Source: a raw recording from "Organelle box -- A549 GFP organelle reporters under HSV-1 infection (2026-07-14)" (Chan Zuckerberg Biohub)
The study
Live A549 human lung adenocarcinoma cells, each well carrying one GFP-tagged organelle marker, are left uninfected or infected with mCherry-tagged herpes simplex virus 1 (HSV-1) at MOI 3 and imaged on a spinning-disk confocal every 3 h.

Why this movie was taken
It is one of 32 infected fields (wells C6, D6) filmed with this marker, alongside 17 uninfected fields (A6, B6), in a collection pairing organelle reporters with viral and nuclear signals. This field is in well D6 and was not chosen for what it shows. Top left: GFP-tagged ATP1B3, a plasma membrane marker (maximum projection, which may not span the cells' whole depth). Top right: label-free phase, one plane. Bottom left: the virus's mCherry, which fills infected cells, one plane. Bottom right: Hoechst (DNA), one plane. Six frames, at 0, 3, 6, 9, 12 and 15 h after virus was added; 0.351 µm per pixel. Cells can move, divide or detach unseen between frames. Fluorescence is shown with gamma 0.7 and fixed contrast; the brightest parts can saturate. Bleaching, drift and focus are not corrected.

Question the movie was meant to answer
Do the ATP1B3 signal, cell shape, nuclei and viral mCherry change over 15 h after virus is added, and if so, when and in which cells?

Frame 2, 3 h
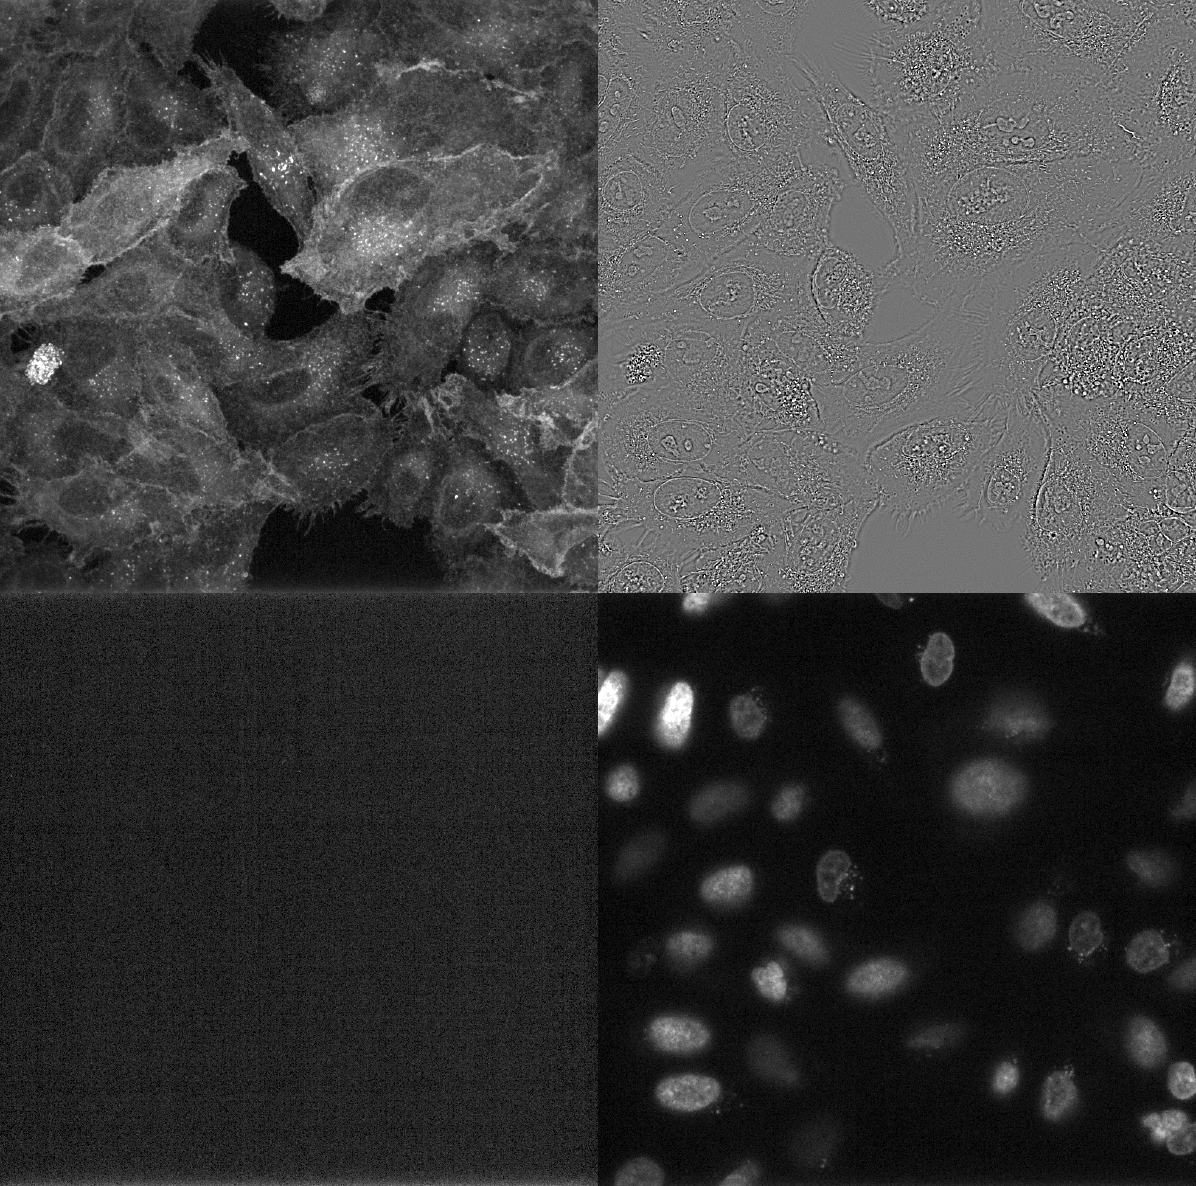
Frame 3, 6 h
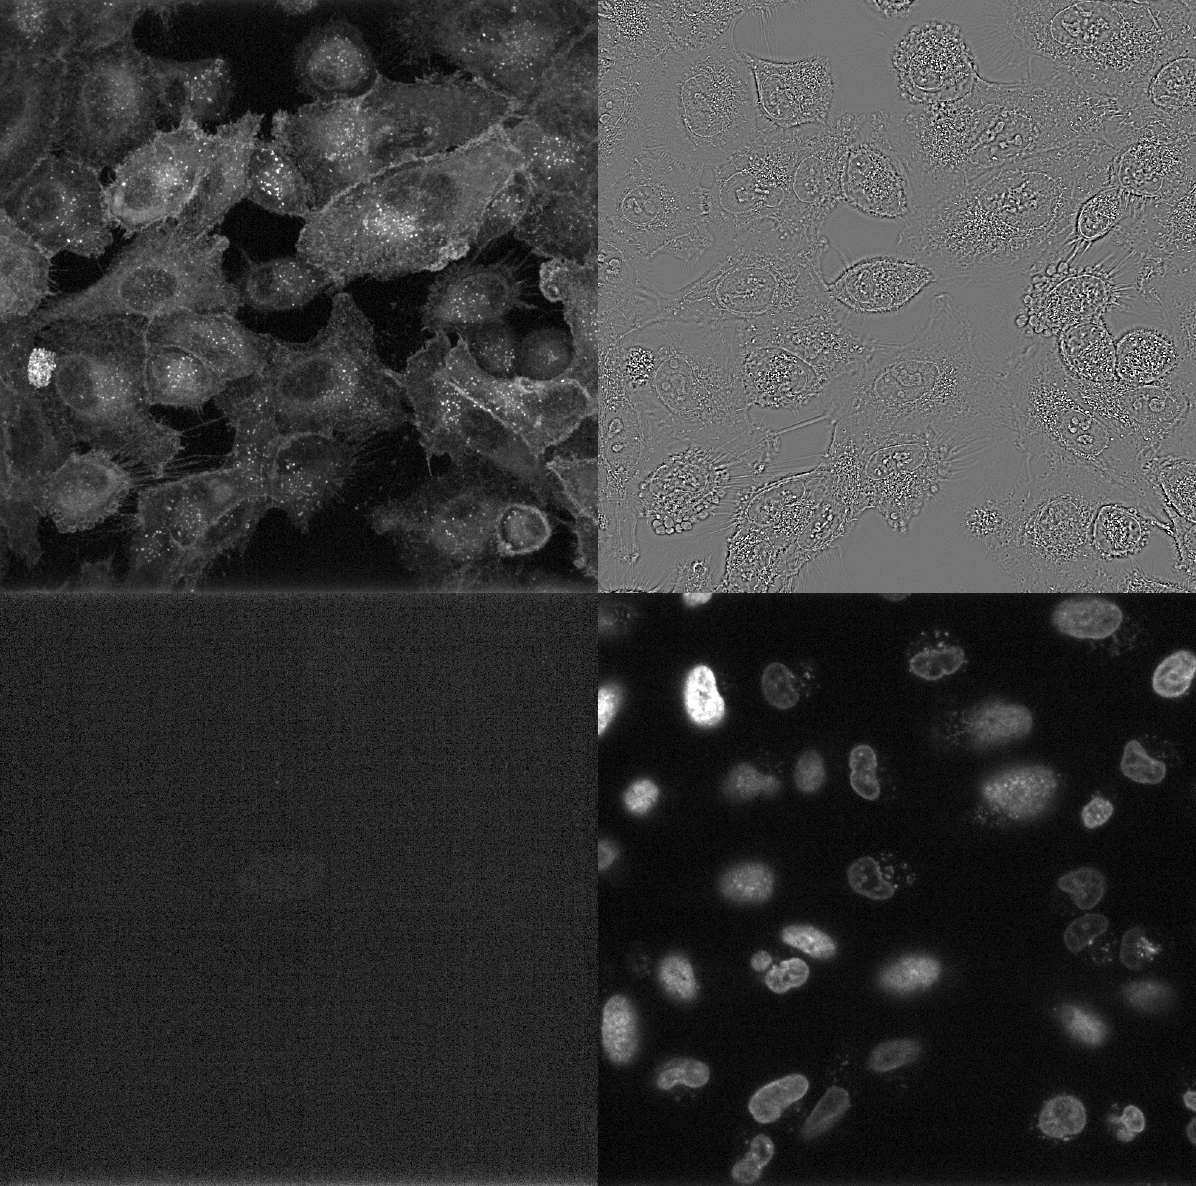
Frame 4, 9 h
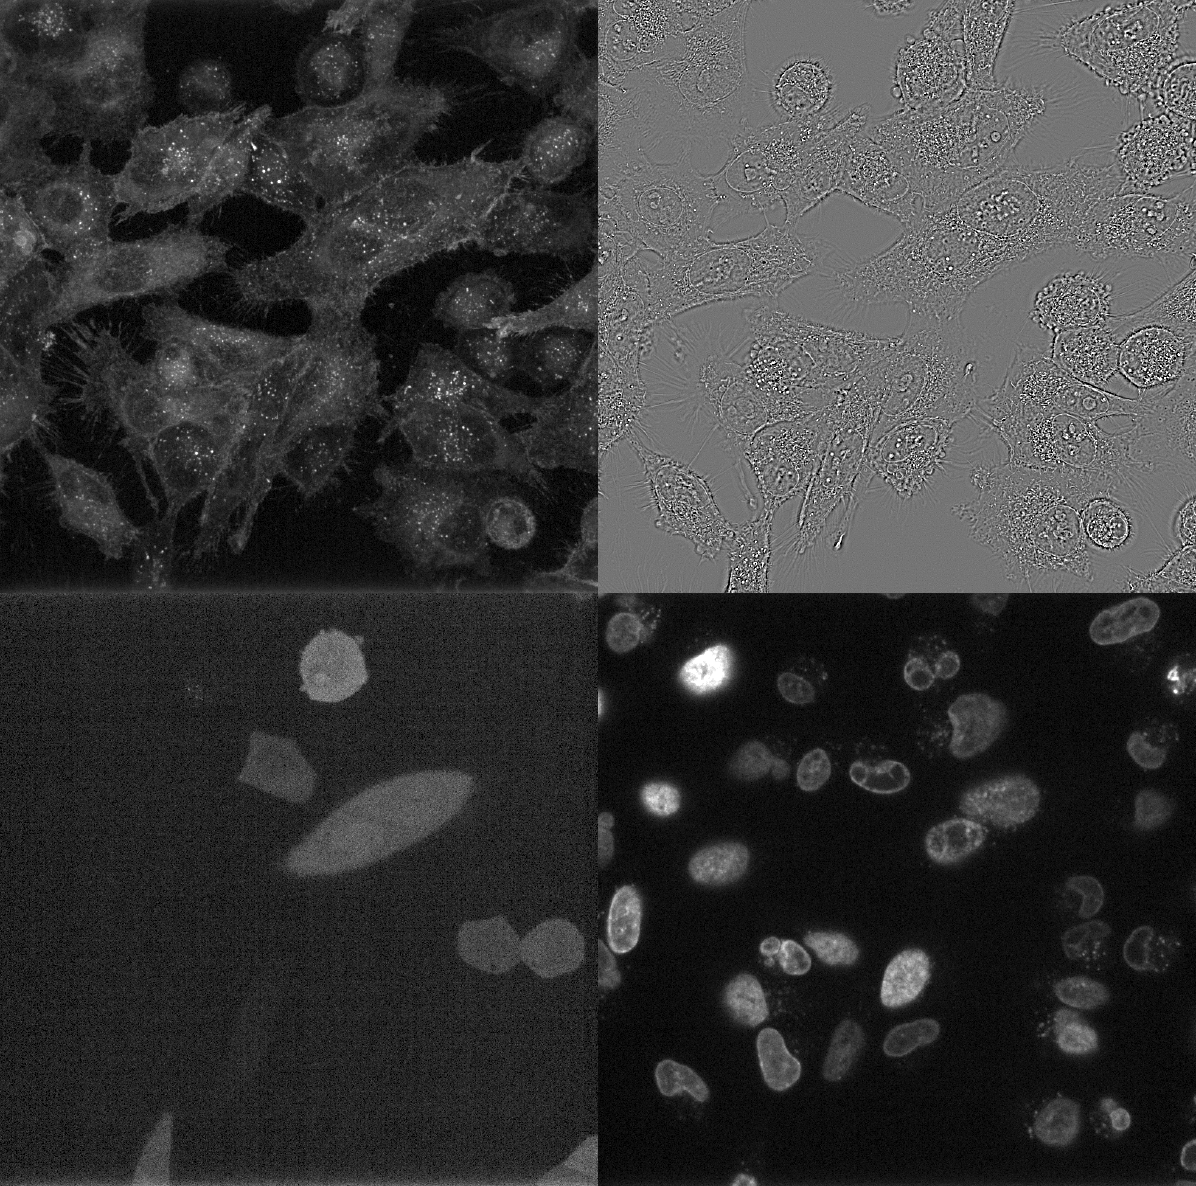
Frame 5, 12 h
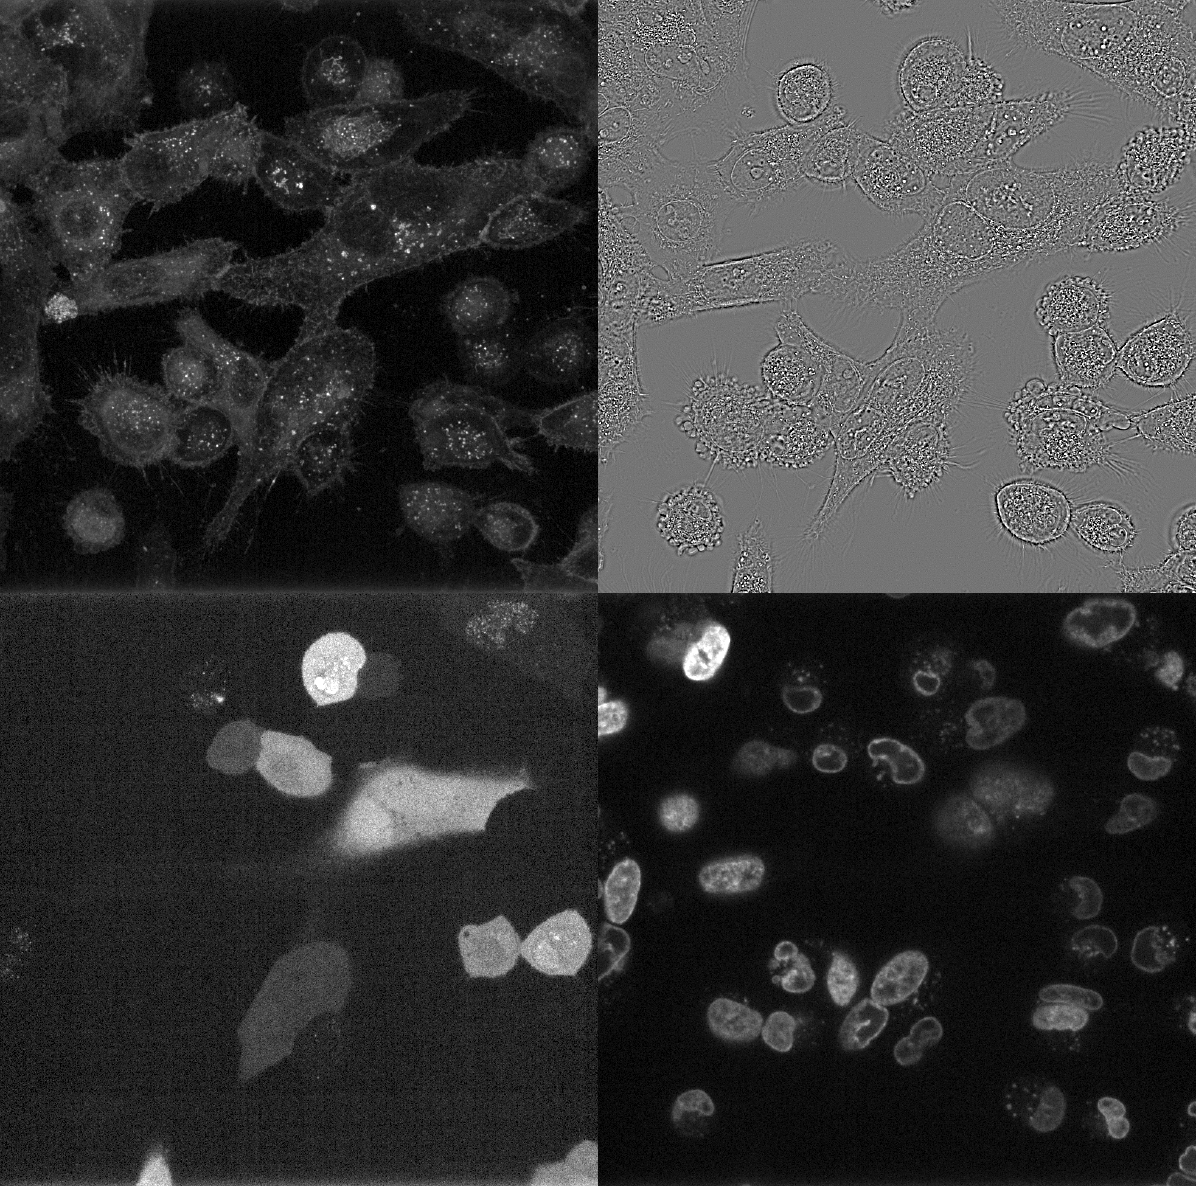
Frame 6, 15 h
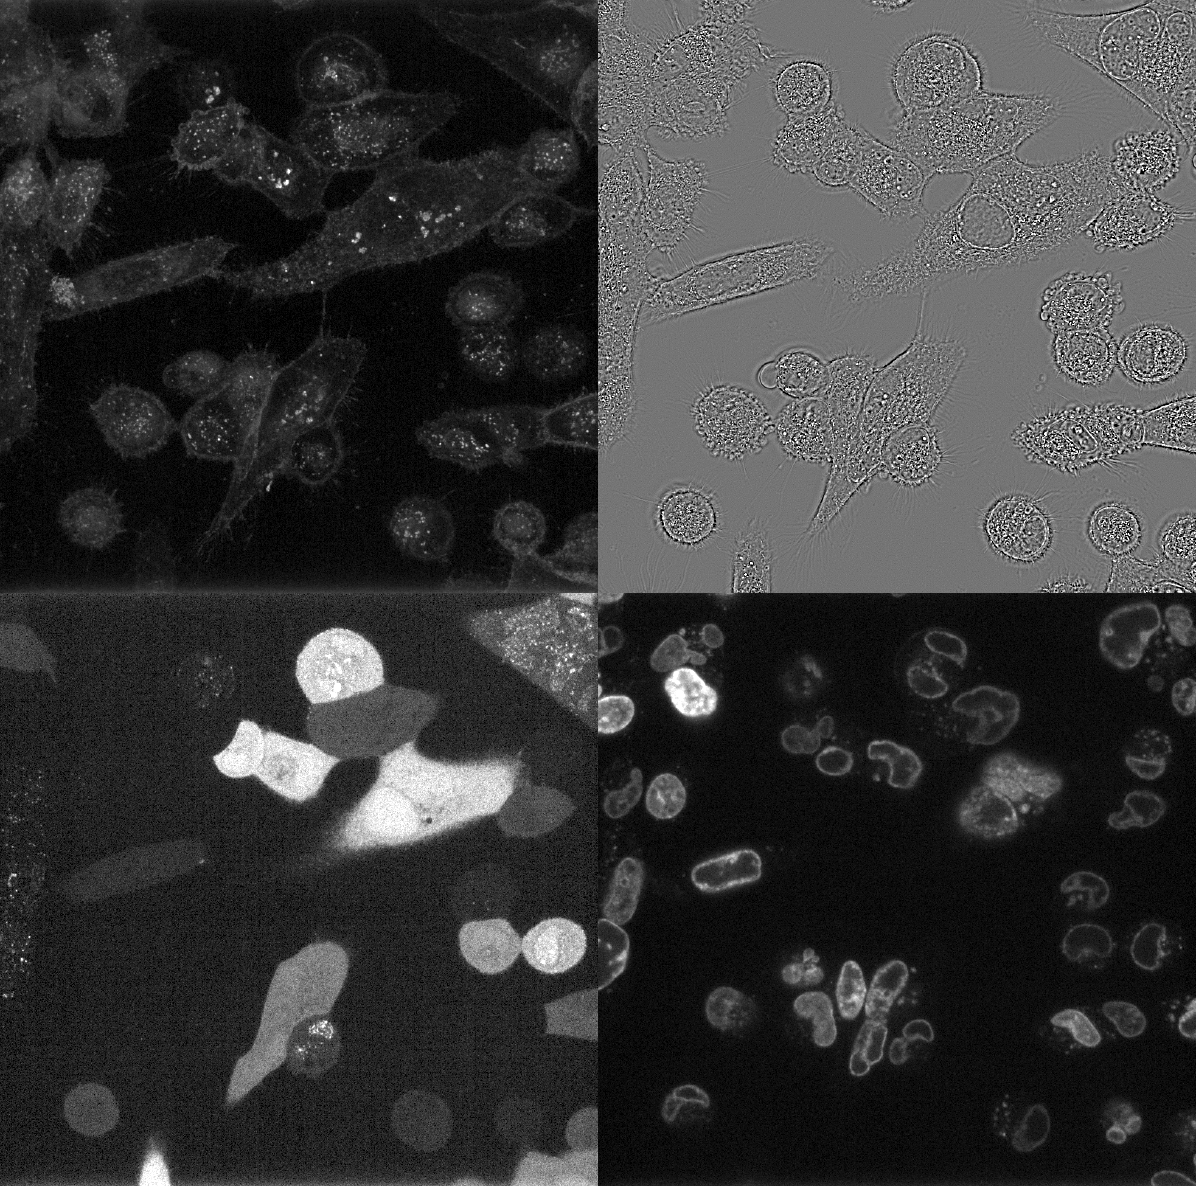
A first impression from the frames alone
Fine punctate mCherry in cells that stay flat, in some places without diffuse mCherry. Seen: the corner cell shows many puncta over a faint fill at 12 h, and stronger puncta spread through a still-flat body at 15 h. Smaller clusters of puncta lie over flat cells on the left with little or no diffuse signal. Most other positive cells are evenly filled. Inference: the puncta could be mCherry taken up from dying cells and held in lysosomes (mCherry tolerates acid), virus or light-particle clusters, or a distinct infection state in cells that resist rounding. If uptake came first, mCherry would not always report viral expression in the same cell.

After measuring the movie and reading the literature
Herpes reporter dots often first seen in nuclei
In some herpes-infected cells the red viral signal appears as fine dots, and where the dots are dense when first seen they lie mostly over the cell nucleus, where herpesviruses build new shells, which fits viral assemblies better than red protein swallowed from dying neighbours.

The claim kept: dense mCherry dot clusters are mostly over nuclei when first seen (7 of 7 clusters with at least 15 spots, 5 of 7 beyond a shifted-mask null). It does not extend to all dots: over all 23 first-seen clusters the nuclear excess holds in 13, passes the null in 7, and four have no nuclear dot. The 15-spot cut was chosen afterwards. Tests that would decide the cause (capsid or lysosome stain, the tagged gene, an mCherry z-stack) cannot be run here.

The first reader saw fine mCherry dots in flat cells, some without diffuse mCherry, and suggested uptake from dying neighbours, virus clusters or a distinct infection state. The dots are real: uninfected fields are blank and infected fields nearly blank before 9 h.

Registering the four panels changes the meaning. In the corner cell at 12 h, 48 dots lie inside the Hoechst outline and none in a ring of similar area; C6 fields give 46 vs 3, 33 vs 4 and 32 vs 7. In six cells or regions followed, surrounding dots rose later in 6 of 6, though brightening and cell rims inflate this. Flatness is not a defining feature, since some punctate cells are round. The left edge at 12 h has 3 nuclear and 4 surrounding spots, so uptake stays possible there.

The imaging bears on this. mCherry and Hoechst are single planes, so their overlap is not made by projection, but section thickness could superimpose dots above or below a nucleus. GFP is a projection, which weakens the colocalisation test. Reduced size and gamma merge dots and hide faint fill. With 3 h sampling, 'first seen' is not 'first formed'.

The best explanation is virus-made nuclear assemblies, possibly capsids or tag aggregates. Capsids are built in the nucleus (established knowledge). The nearest paper opened, PMC8673650, shows VP26-mCherry capsids as nuclear spots; PMC3432071 shows nuclear aggregates of tagged VP26. Against a capsid reading: dots here are not excluded from DNA-rich areas as published capsids are, many cells fill evenly with no dots, and the record does not name the tagged gene.

What is left as new is small: filled and punctate cells side by side, and one apparent three-nucleus body with puncta in one nucleus. Infection stage, a mixed stock or separate soluble and assembled pools could explain it. In these movies, diffuse mCherry alone may undercount positive cells.

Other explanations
1. Uptake of mCherry from dying cells into lysosomes: about 5% for dense nuclear clusters; about 25% for sparse or cytoplasmic dots (left edge, four clusters with no nuclear dots). Against: nuclear location. Puncta do not follow GFP puncta (r -0.073 to 0.009, inside the shifted null) or Hoechst dots (-0.059 to 0.068; the highest, at the left edge, about 1.8 SD above null). This is weak: ATP1B3 is not a lysosome marker and GFP is a projection while mCherry is one plane.
2. Free viral mCherry plus nuclear condensates, replication compartments or protein aggregates that are not capsids, about 20%. For: even fill is the commonest positive state; some cells have both patterns. Not separable from capsids here.
3. Two reporter variants in the stock (soluble and fused), about 10%, overlapping the above. Untested.
4. Dots lying just above or below a flat nucleus within the optical section, about 10%. Against: sharp match to the nuclear outline in the corner cell (48 vs 0). No z-stack to exclude it.
5. Surface debris or input virions, under 5%: almost no dots at 0-6 h.
6. Bleed-through or noise, under 2%: blank uninfected fields.

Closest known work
NEAREST: PMC8673650 (passages read): HSV-1 VP26-mCherry, Hoechst, spinning disk, 4-12 h. Same: mCherry puncta in nuclei with marginated chromatin, identified as capsids. Different: Vero cells, higher resolution, known tag, capsids enriched in DNA-poor areas (not seen here); the passages read do not describe fill-only cells. Left as new: only the side-by-side filled and punctate cells, unexplained.
PMC3432071 (passages read): VP26 fusions form nuclear aggregates depending on tag, cell type and stage, often without capsids. Same: nuclear signal varying between cells. Different: fixed times, not A549.
PMC12716837 (passages read): eYFP-VP26 puncta in nucleus and cytoplasm at 16 h, ratio used to score egress. Different: frozen U2OS cells, other tag.
PMC3116869 (abstract only): in pseudorabies virus, VP26-mRFP accumulates in nuclei and soluble dTomato fills cells. Different: two engineered viruses, neurons.
PMC5161387 (passages read): mCherry level per cell follows number of viral genomes; nuclear-targeted mCherry, no puncta in the passages read.
PMC7948757 (passages read): single HSV-1-infected cells at one time are at different stages.

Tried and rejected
Lysosomal reading: no association with GFP or Hoechst dots, a weak test. Phase granules: one of five regions just exceeded its null (upper-left 15 h, r=0.095 vs null max 0.085), unlikely to matter among 15 tests. Field-wide nucleus/ring counts: rejected because bright cell edges are called as spots. Hand-picked cells overstated the pattern, so an unselected census was added and the claim narrowed to dense clusters. Exclusion from DNA-rich areas: tested, not found. Class counts are approximate. A check returned nothing and was rerun as a check.

